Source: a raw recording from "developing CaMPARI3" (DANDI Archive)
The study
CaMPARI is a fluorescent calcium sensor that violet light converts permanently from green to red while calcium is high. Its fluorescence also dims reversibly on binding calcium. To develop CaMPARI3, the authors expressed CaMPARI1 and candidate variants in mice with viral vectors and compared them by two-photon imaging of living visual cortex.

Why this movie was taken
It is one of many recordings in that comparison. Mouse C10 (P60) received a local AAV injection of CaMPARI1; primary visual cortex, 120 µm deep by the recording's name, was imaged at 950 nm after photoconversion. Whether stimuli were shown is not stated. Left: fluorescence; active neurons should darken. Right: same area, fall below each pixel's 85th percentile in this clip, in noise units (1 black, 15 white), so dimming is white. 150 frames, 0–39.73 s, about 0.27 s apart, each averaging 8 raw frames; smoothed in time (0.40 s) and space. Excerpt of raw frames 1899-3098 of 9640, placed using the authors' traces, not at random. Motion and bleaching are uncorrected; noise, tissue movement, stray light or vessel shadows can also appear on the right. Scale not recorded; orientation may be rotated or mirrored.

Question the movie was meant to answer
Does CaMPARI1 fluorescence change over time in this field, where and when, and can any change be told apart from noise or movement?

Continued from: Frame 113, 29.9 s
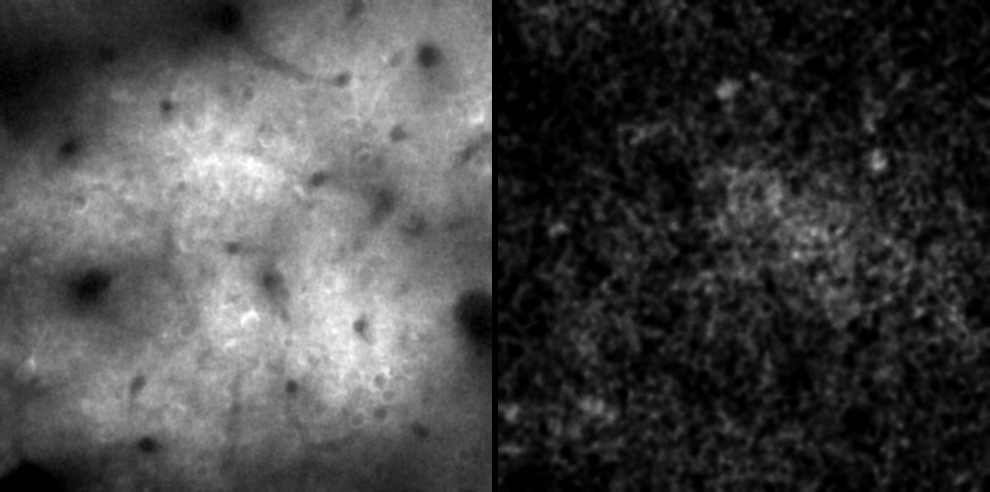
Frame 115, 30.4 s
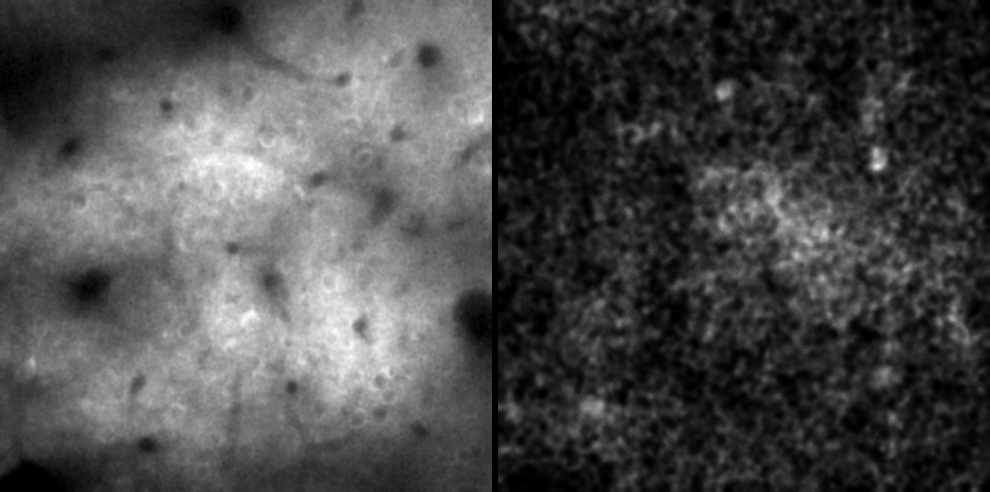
The third episode is still building, with calcium possibly rising in more dendrites and axons, but the fall remains largely shared. By 30.4 s the patch has lost 2.8% since 29.3 s and the outer field 2.1%. In the dimming map the patch is strongest along an oblique band of neuropil, where the first two episodes also concentrated, because this new loss adds to an older one. A thin curved streak strengthens again along the margin of the large field-edge vessel, as in both earlier episodes, so a blood-flow change probably still contributes.

The soma-sized source beyond the patch passes the persistence test I set: it holds its place and strengthens, to about 7% below its surroundings, which favours one neuron still taking up calcium. A separate, diffuse streak nearby brightens in line with it. This could be a dendrite, but the gap between them leaves another cell or process possible.

The second distant spot holds with little growth. On the far side of the patch, another soma-sized spot emerges faintly at 30.1 s and is clearer at 30.4 s, too recent to separate from noise.

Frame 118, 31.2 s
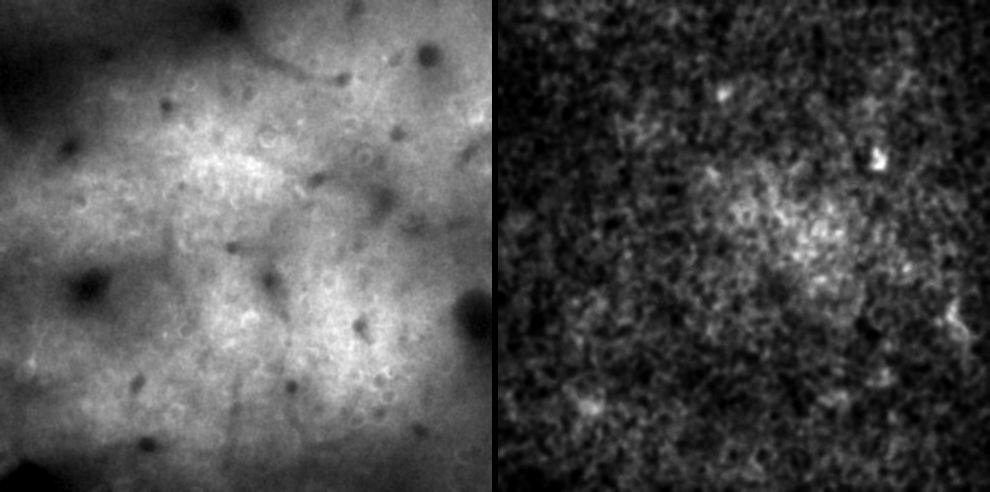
The third episode now slows across the field and continues slightly faster in the central neuropil, as if calcium were still rising in locally driven dendrites and axons. From 30.4 to 31.2 s the patch loses 1.1% and the outer field 0.5%. Dimming is densest toward the end of the oblique band nearer the large field-edge vessel, where several small foci stand out. The difference argues against a purely uniform brightness drift, but over the whole episode the extra loss in the patch is small, far less than in the first. The streak along that vessel's margin sharpens over the same interval, so a blood-flow change remains a real contributor.

The soma-sized source beyond the patch keeps its place and strengthens to about 9%, probably because calcium entry in one neuron still outpaces clearance. The diffuse streak beside it fades meanwhile, so my suggestion that it was this neuron's dendrite now looks weaker; a separate process is likelier.

Two other compact spots, on opposite sides of the patch, persist with little net change. Their persistence favours sustained local calcium over noise.

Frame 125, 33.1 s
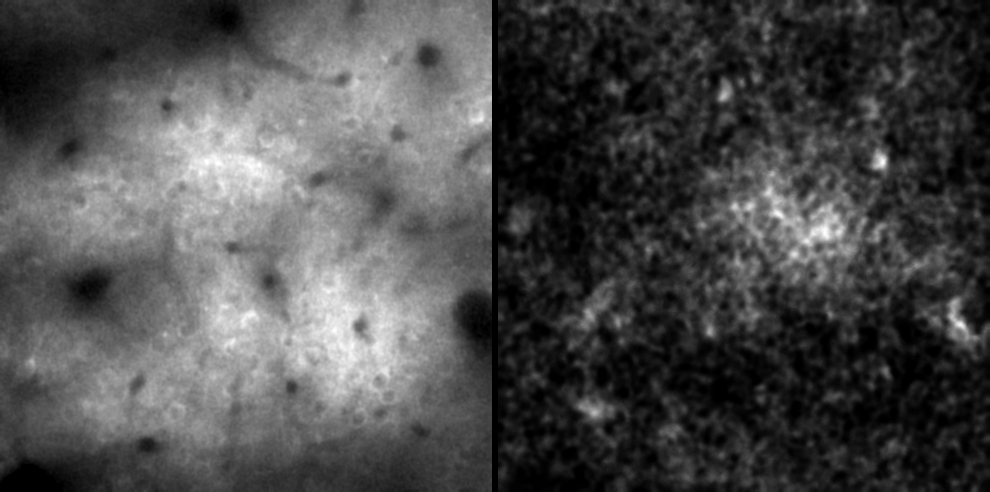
The third episode is narrowing to the central patch, as if calcium stays high in locally driven dendrites and axons while the surrounding neuropil recovers. The patch changes little until about 32.0 s. From 32.5 s dimming then condenses along the oblique band, and a compact focus at one end strengthens through 33.1 s, perhaps one neuron or a knot of active processes. Meanwhile the well-labelled tissue on one side of the patch brightens by about 1.4%, while the patch loses another 0.3%. These opposing changes argue against a uniform brightness drift, although vessels constricting in one part of the field before another could look similar.

Two soma-sized sources outside the patch seem to be clearing calcium. Both strengthen to about 32.3 s. The stronger then weakens gradually in place, and the other falls faster and is much fainter by 33.1 s. Their different declines suit separate neurons ending their bursts. The streak at the field-edge vessel persists and broadens, so any vessel change there has not yet relaxed.

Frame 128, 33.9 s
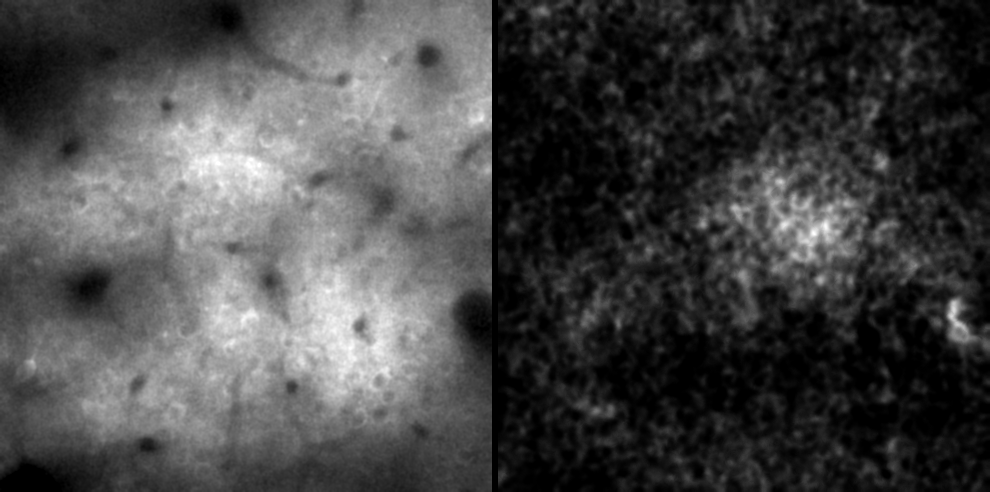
Calcium appears to be clearing from most neurons and neuropil outside the central patch, while the dendrites and axons within it stay active. The surroundings brighten by about 0.7% from 33.1 to 33.9 s and the quiet band beyond the patch deepens in the dimming map, yet the patch persists with only a slight loss of strength. Its compact focus softens from 33.6 s into a mesh of small foci, so many processes with mixed timing now seem likelier than one dominant neuron.

The strongest soma-sized source outside the patch fades in place and is faint by 33.9 s, and two other distant spots weaken too. This gradual loss fits calcium clearance after firing slows. A narrow streak emerges beside the patch from 33.6 s; it could be a dendrite, but a vessel profile lies close by.

The streak along the field-edge vessel sharpens into a thin curve and is now at its darkest, just as the patch is darkest relative to the rest of the field. The two have risen and fallen together so far, so a common vascular cause may account for part of the patch signal.

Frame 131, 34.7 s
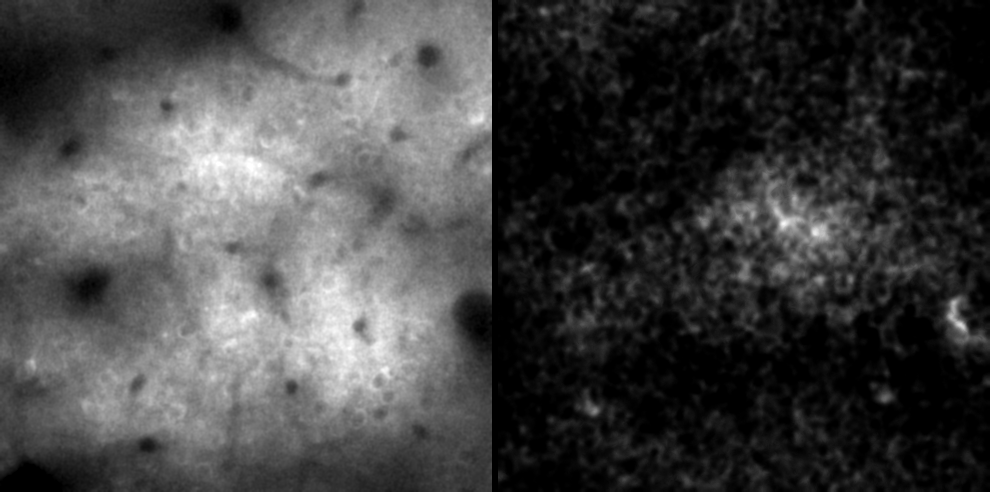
Calcium is clearing from most of the neuropil, leaving a few active processes or cells inside the central patch. The patch weakens gradually from its margins through 34.7 s, brightening by about 1.4%. Within it, two compact foci stay strong, and a thin curved line running into one of them becomes distinct from 34.1 s, with a shorter arc apparently bridging the two by 34.4 s. A dendrite joining an active soma could look like this, but so could several processes that merely cross. Either way, my reading of a mesh with no dominant source now looks too simple, because falling neuropil dimming has exposed more sustained signals.

The streak beside the patch fades by 34.4 s, so it was brief and remains unexplained. In the quiet tissue well away, one faint elongated source condenses into a compact spot. Another strengthens from about 33.9 s to 5% below its surroundings at 34.7 s and lies on a clear ring-shaped cell body, so it probably reports one neuron starting to fire while the tissue around it recovers. The field-edge vessel streak persists, so the vessel change there has not relaxed with the neuropil.

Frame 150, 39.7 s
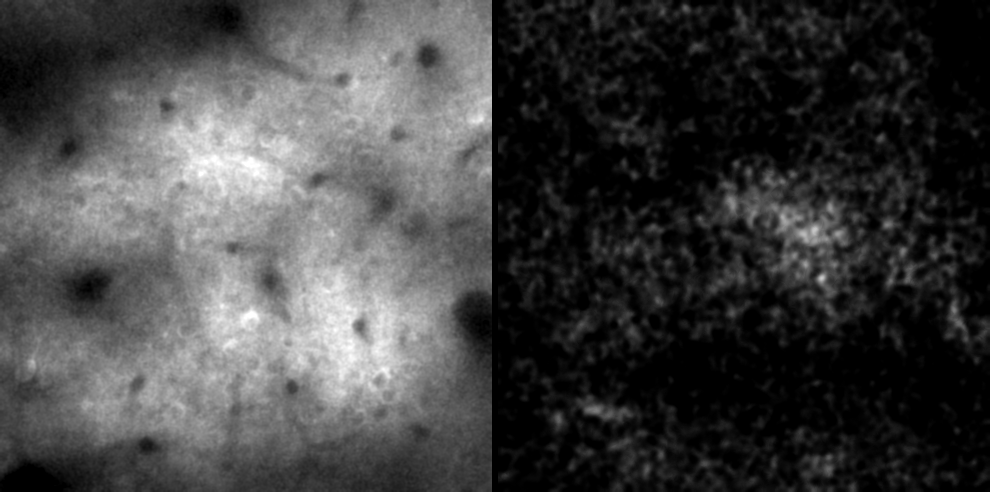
The third episode settles into a plateau instead of ending: the central patch stays about 11% darker than at the start, against 3% outside, with no dominant source. The two compact foci and the line joining them lose distinctness by about 35.5 s, and small foci then appear at different sites along the oblique band through 39.7 s, as if different processes were active in turn, though some are no larger than noise. A small dark-centred ring in the patch recurs in place from 37.3 s, perhaps an active soma or a quiet one within active neuropil.

The neuron near the large dark vessel profile dims again, weakly, around 38.1 s, together with the source near the field-edge vessel. The pair also peaked together near 27.5 s, which hints at shared input. Elsewhere the elongated source persists and strengthens late, while its neighbour on the ring-shaped cell body weakens quickly.

The vessel streak fades in the dimming map but, like the patch, remains about 9% darker than at the start relative to the outer field, so a lasting vascular change could sustain both. Uniform bleaching cannot explain so local a deficit.

Overall, CaMPARI1 does dim: fixed sources on cell bodies are the best calcium evidence, while the broad episodes remain ambiguous. The clip ends before a fourth could test the 12 s rhythm.

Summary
Neurons in mouse visual cortex express CaMPARI1 in somata and a dense neuropil. Firing admits calcium, which dims the sensor, and clearance restores brightness. Two local sources dim from about 3.5 s. The whole field then dims three times, from about 4.5, 16.5 and 28.6 s, by 3–4% outside a central patch. The patch falls by 11% in the first episode, 7% in the second and only 5% in the third, when the new loss is nearly even across the field. It recovers incompletely each time and ends about 11% below its start. Compact sources turn on and off at different times, probably as individual neurons or processes accumulate and clear calcium. The strongest, near the large dark vessel profile, dims from 22.7 s, peaks at 15% near 27.5 s, has largely recovered by 30.4 s and dims again weakly at 38.1 s. A streak at the field-edge vessel closely follows the extra dimming of the patch, so blood-flow change probably contributes.

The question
Partly answered. CaMPARI1 fluorescence does change, both across the neuropil and in soma-sized sources. The best calcium evidence is local dimming of 8–15% that holds its place for seconds, often while its surroundings recover: the neuron near the large vessel profile (22.7–30 s), the source that is active at 8–10 s and again at 21–25 s, and the compact source beyond the patch (29.3–34 s). The first two lie on ring-shaped cell bodies and the third on a dark-centred profile. Random places rarely exceed 3%. Lateral movement is below a tenth of a pixel, and the tissue's fine texture keeps its contrast, so movement or defocus is an unlikely cause. The broad episodes remain ambiguous: calcium-insensitive GFP also dims in this layer during visual gratings, through blood absorption (PMC12119086), and here there is no such reference and no stimulus record.

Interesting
1. The broad episodes begin about 12 s apart. In five other CaMPARI1 recordings of this dataset, from other fields and mice, mean brightness also tends to dip on a 12 s cycle, weakly in one, with similar timing counted from the start of each recording (about a 1 in 100 chance of such alignment). An external schedule such as repeated visual stimuli is therefore likelier than a free-running network or vessel rhythm. Whether neurons or stimulus-driven blood flow carry it is open. Test it with the stimulus log, blank trials and a calcium-insensitive label.

2. The same central patch dims most in the first two episodes and never fully recovers. A recurrent local network, shared input or a dilating overlying vessel could cause this. Location is fairly certain, neural origin only weakly so. Test it with GCaMP or GFP imaging of the same field, mapped visual responses and vessel diameters.

3. Several active sources lie on dim, ring-shaped cell bodies rather than the brightest ones. Very active neurons may have lost green sensor through earlier photoconversion; weak expression or out-of-focus somata could also explain it. This is a low-confidence guess. Test it by imaging red and green before and after violet light, with a nuclear marker and a depth stack.

